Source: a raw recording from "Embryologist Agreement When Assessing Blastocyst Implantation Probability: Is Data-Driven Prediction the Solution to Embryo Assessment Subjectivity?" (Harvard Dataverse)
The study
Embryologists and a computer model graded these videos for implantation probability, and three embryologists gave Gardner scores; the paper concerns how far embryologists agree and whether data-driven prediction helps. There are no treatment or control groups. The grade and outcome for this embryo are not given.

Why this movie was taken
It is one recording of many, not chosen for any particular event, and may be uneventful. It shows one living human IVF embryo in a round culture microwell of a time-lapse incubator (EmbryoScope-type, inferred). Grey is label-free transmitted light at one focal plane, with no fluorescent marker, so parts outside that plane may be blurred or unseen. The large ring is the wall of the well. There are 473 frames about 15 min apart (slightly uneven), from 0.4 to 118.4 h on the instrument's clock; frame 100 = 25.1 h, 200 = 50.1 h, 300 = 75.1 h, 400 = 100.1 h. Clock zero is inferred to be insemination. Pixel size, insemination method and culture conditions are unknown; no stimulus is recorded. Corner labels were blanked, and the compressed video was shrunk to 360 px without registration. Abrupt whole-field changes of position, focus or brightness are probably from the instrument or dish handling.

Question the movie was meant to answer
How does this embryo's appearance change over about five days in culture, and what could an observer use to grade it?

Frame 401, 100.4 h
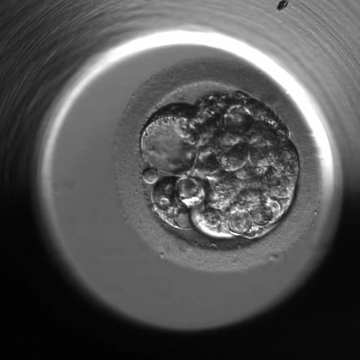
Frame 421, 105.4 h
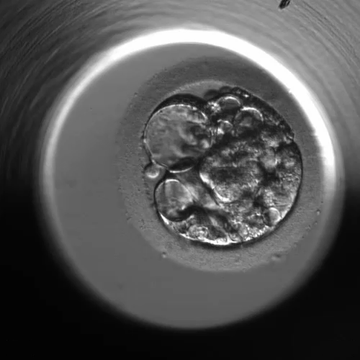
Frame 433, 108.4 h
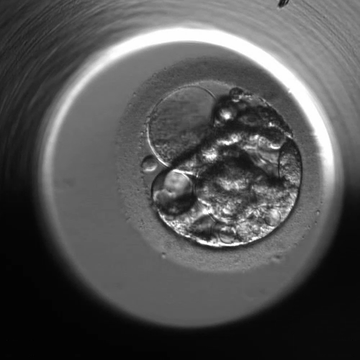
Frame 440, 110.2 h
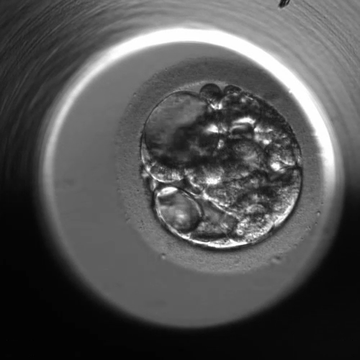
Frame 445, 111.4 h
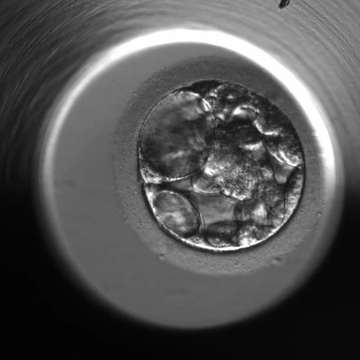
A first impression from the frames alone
The sphere clears and swells just after the adjacent cavity collapses. Frames: the space beside the central clump shrinks within one interval at 106.2-106.4 h. The sphere does not collapse with it. It turns clearer from about 106.4 h and reaches the zona by 107.9-108.4 h. Inference: the sphere has a separate seal, and some lost fluid may have moved into it, or lower surrounding pressure may have let it expand. This hydraulic coupling of opposite sign is not explained by simple leakage outside the embryo.

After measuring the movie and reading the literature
Embryo's bubble stalls, then clears and swells later
In one human embryo a small fluid space largely vanished within 15 minutes, yet the large bubble beside it showed no gain in measured size for about an hour and a half, and only then abruptly lost its dark rim and swelled.

What cannot be tested comes first. One focal plane gives no true volumes, there is one event in one embryo, and an automatic fit of the sphere's outer outline failed. Claims below concern the inner rim and the visible cap.

By day four this embryo has peripheral cells full of vacuoles. In one, at the upper left, a clear sphere forms over frames 378-387. It enlarges slowly for hours, with a dark cap outside a bright inner rim. From about frame 419 a separate clear space opens beside the central clump.

The first reader saw that space shrink suddenly. This is right: its traced area falls from 1268 to 408 px2 between frames 424 and 425, with the well and focus steady. The small sphere's edge moves inward about 6 px at that step. Outward leakage is the simple reading, and rapid leakage through transiently open junctions is an established account of collapse, but leakage was not measured.

The swelling is mistimed. The inner radius is 35.7 px at frame 424 and lower in all six frames that follow, reaching 33.9 at 430; a fit without per-frame seeds also shows no rise. The interior does become slightly brighter and smoother at 425, which favours the first reader a little. Still, neither transfer at the moment of collapse nor immediate elastic expansion is seen.

A different event follows about 1.5 h later. Between frames 430 and 431 the dark cap vanishes in one interval, its minimum grey rising from 27.6 to 87.6 after 33 frames at 24-33. Sizes at 431-432 are unresolved, as the two fits disagree; by 433-434 the radius is about 38-43 px. Part of this may be a change in which boundary is visible, since the cap's outer edge already lay near the later outline; how much is not known.

I infer that a vacuole ballooned until its surrounding cytoplasm thinned, slipped aside or lost volume control. Rotation of the sphere is an open alternative. Whether the collapse contributed cannot be told.

None of three other movies has a comparable sphere; two show collapse-like shrinkage by eye. Vacuolated cells and early collapse are both in print, the nearest paper opened being PMC9627164. I found no paper on this sequence. The record does not mention it, and the source paper could not be found to read. Opposite-sign hydraulic coupling is not supported; what remains is a modest case of a vacuolated embryo.

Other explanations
A. Fluid transfer from cavity into sphere (first reader): about 5%. Predicts gain at 424-425; spherical-equivalent volume goes 191k -> 182k px3 there and 163k by 430. Small brightening at 425 fits it weakly; out-of-plane gain is not excluded.
B. Decompression: about 8%. Immediate expansion is contradicted by flat or falling radius; a delayed effect through the cell's shell failing 1.5 h later is not excluded.
C. Same-sign coupling, both filling at 421-424 and both stopping at 425: about 10%. One event, and the size of the 421->422 step depends on the fit.
D. Display or field-wide focus artefact: under 3% for cavity loss and cap loss. Local rotation or rise of the sphere hiding its cap at 431: about 15%.
E. Sphere is a second trophectoderm-lined cavity: about 15%; disfavoured by its origin.
These overlap and need not sum to one.

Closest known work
Nearest, PMC9627164 (opened, passages): vacuoles in day 3-4 human embryos under time-lapse, vacuole-containing cells tracked as joining or excluded from compaction; vacuoles described as liquid-filled inclusions, possibly fused small vesicles. Same: vacuolated peripheral cell. Differs: no growth curve of a vacuole around a cavity collapse in the passages read. What is left as new: only this one sequence (stall at collapse, cap loss 1.5 h later).
PMC11247853 (opened, passages): collapse as failure of paracellular sealing with rapid leakage; 5.6% of blastocysts collapse only before full blastocyst; most re-expand within 3 h. Same: rapid loss and refilling. Differs: no adjacent vacuole.
PMC8445475 (opened, passages): theory of fluid exchange between lumens; it would describe transfer, which the timing does not show.
PMC6993169, PMC10546075 (not opened; abstract openings): collapse and outcome.

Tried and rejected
Coarse circle search: near-best solutions spanned wide radii; replaced by rim snapping with overlays and a seedless grid check. The dark-line version of that grid check was unstable. Automatic outer-outline fit: overlays show it jumping to the zona or inner rim and diverging; no value from it is used. First zona mask lay on empty medium; replaced by two zona patches. Zona values in a check fall at 431, but that annulus includes the sphere edge. Edge rows in a check after 430 no longer mark the cap. Whole-embryo area, suggested by the first reader, was not traced. Searches on two cavities, fluid-filled cells and hydraulic coupling found no match.

